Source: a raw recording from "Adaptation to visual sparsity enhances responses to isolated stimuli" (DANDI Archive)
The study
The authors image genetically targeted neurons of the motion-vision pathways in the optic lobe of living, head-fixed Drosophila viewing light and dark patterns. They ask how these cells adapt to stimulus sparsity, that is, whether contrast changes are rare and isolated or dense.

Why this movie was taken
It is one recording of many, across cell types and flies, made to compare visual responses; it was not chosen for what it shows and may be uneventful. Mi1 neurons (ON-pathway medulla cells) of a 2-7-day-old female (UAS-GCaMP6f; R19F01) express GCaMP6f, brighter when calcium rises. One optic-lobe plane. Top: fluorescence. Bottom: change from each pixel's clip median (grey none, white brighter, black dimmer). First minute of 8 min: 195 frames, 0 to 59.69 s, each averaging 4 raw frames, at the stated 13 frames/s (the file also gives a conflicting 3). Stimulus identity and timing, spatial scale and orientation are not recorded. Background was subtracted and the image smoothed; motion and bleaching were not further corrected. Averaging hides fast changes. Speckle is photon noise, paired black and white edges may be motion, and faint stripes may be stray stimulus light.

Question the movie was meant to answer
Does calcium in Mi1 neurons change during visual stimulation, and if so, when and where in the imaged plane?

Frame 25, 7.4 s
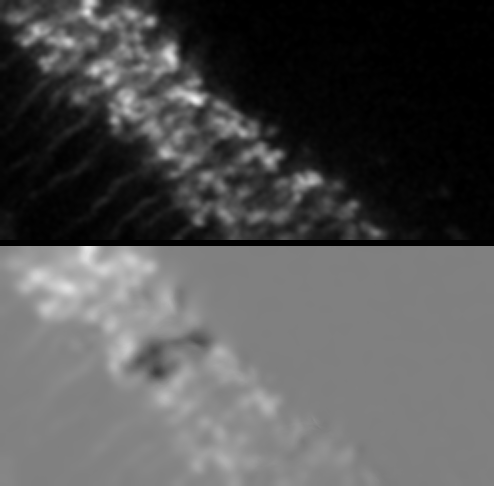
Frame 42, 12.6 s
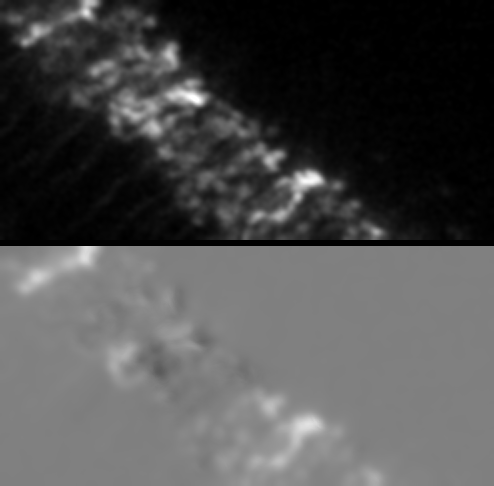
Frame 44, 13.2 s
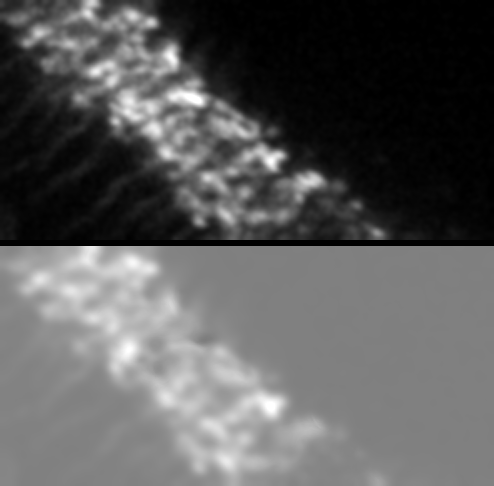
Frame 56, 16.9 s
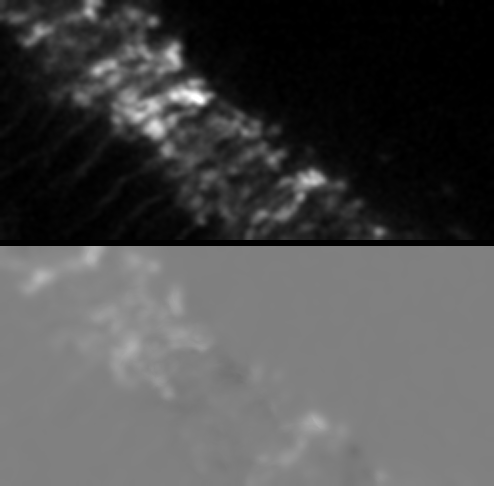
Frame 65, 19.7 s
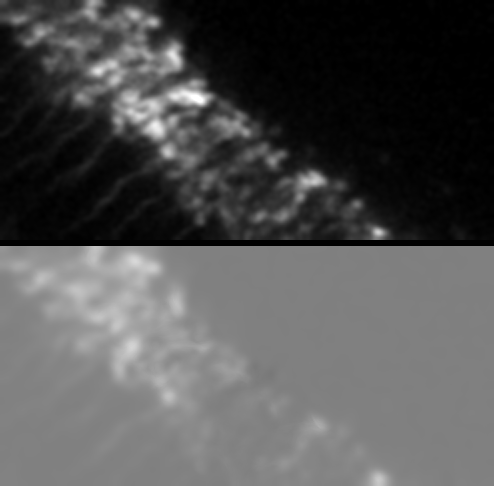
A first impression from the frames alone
Mi1 responses repeat as a four-part cycle of about 24 s, alternating in direction. Shared calcium responses near 7.4, 13, 20, 25.5 and 32 s recur near 32, 37.4, 44, 49.6 and 56 s with matching direction. Strength also recurs: broad near 20 and 44 s, weakest near 25.5 and 49.6 s. A fixed response delay after a flash cannot reverse the order of columns, so moving light edges or bars, probably four conditions shown in turn, fit best. The weak member always follows the broad one, so stimulus contrast and carry-over adaptation cannot be separated here. Order effects matter for a study of adaptation to stimulus history.

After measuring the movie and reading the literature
Fly visual neurons follow a repeating four-step pattern
In one fly's first minute of recording, a row of visual neurons lights up nine times in alternating directions, in a pattern repeating about every 24.3 seconds, which is most simply the experimenters' own looped display of moving light and dark shapes.

Mi1 cells form a row in the fly's medulla in which neighbours view neighbouring points in space, so an object moving across the view should light the row in order, and one moving back should reverse it. The stimulus log, the other seven minutes and a shuffled-order control are unavailable, so the cause below is inferred.

What is seen, in one fly: after 7 s, nine brief calcium responses cross most of the row, and the order alternates in 9 of 9. This holds after image registration, with 8, 16 or 24 position bins, three masks and a second timing measure. One early analysis with a wide window and the row's poorly responding end failed for 2 of 9 events. Seven synchronous, flash-like responses in another Mi1 movie give almost no slope, so the method does not create reversals. Stray light is negligible and no frames are repeated. Averaging four raw frames blurs delays that are themselves at most about one frame, but it cannot make them alternate.

The pattern repeats every 24.3 s: correlation 0.90, against 0.64 at half that time after interpolating to a fair lag. Condition times predict events within 0.07 s. Only about two cycles fit in the excerpt, and two earlier peaks lie outside it. Strength is weaker evidence: the four-part labelling ranks 4th of 60, and amplitude profiles alone repeat inconsistently.

The first reader's strength claim needs narrowing. Both weak responses are weak only in lower bins, about half of the other seven events there; the broad response just before is longest in those bins. If epochs are equal, conditions 3 and 4 run 0.11-0.24 s later than their same-direction partners, suggesting a second stimulus type such as opposite contrast.

None of five other movies shows the 24.3 s cycle. One T4/T5 movie clearly shows four sweeps, two each way, so four-condition sweeps occur in the dataset in another order.

A looped display moving in alternating directions explains this best, about 80%. Static bars at two places remain possible: 2-3 of 9 events have step-like latencies. Contrast and leftover adaptation cannot be separated, as the first reader said.

The record gives an abstract without stimulus order; the paper was not found. The nearest paper opened, PMC13211874, already shows Mi1 responses to light onset, and PMC10522332 uses light and dark edge probes. Nothing biological is left as new: this describes the likely display, with a caution about fixed order in this recording.

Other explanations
1. Full-field flash with fixed column delays: under 3%. Order reverses in 9 of 9 events; 7 of 7 flash-like events in rec_16123864 have near-zero slopes (that they are flashes is itself inferred).
2. Static bars or flashes at two places, producing opposite gradients: about 13%. Step-like latencies in 2-3 of 9 events fit it; smoother ones, 6-7 of 9, favour a sweep. Sampling at 0.31 s cannot settle it.
3. A two-condition loop of 12.15 s with differences from drift or adaptation: about 10%. Correlation 0.64-0.69 against 0.90, but only about two cycles.
4. Spontaneous rhythm or tissue wave: about 3%. Strict timing argues against it; not testable without the log.
5. Carry-over adaptation rather than stimulus type behind the weak member: cannot tell. 2 of 2 weak responses are in bins that had just responded longest, but order never varies.
6. Motion, scan order or stray light: under 3%. Result survives registration, scan order cannot reverse, background change is tiny.

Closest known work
Nearest paper opened: PMC13211874 (passages). Same: Mi1 with GCaMP6f, two-photon, transient rise at light onset; C2/C3 tested with moving ON and OFF edges in eight directions. Differs: no looped sequence and no column-by-column Mi1 sweep in the passages read.
PMC10522332 (passages). Same: 6-13 Hz, 930 nm imaging; light and dark edges used to classify T4/T5 regions. Differs: no Mi1, and it does not show that this protocol was used here.
PMC5737883 (passages). Same: motion stimuli, Mi1 discussed as a T4 input. Differs: randomised order, T4/T5 imaged.
Source abstract (record): same data; no cycle or order given.
PMC8371135, PMC5582866: seen only as search abstracts, not opened.
Left as new: nothing biological; only the empirical description of this recording's sequence.

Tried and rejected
Slopes over all 16 bins with a wide peak window failed for 2 events (37.54 and 49.85 s); with a narrower window all 16 bins give 9 of 9. The 12.15 s cycle was first compared unfairly, because its lag falls between frames; interpolating and blurring raised it to 0.64-0.69, still below 0.90. Amplitude profiles alone gave inconsistent repeat correlations. Early peaks (0.31, 4.31 s) and the dim interval 4.9-7.1 s do not fit and were excluded. Sweep speed in degrees was not calculated: scale and orientation are unrecorded. Single columns were not segmented. PROCESSING: averaging 4 raw frames blurs delays and makes latencies step-like; smoothing shares signal between neighbours; neither can make direction alternate. The 1-minute excerpt limits the cycle to about two repeats, so periodicity beyond it is untested. One plane is imaged.

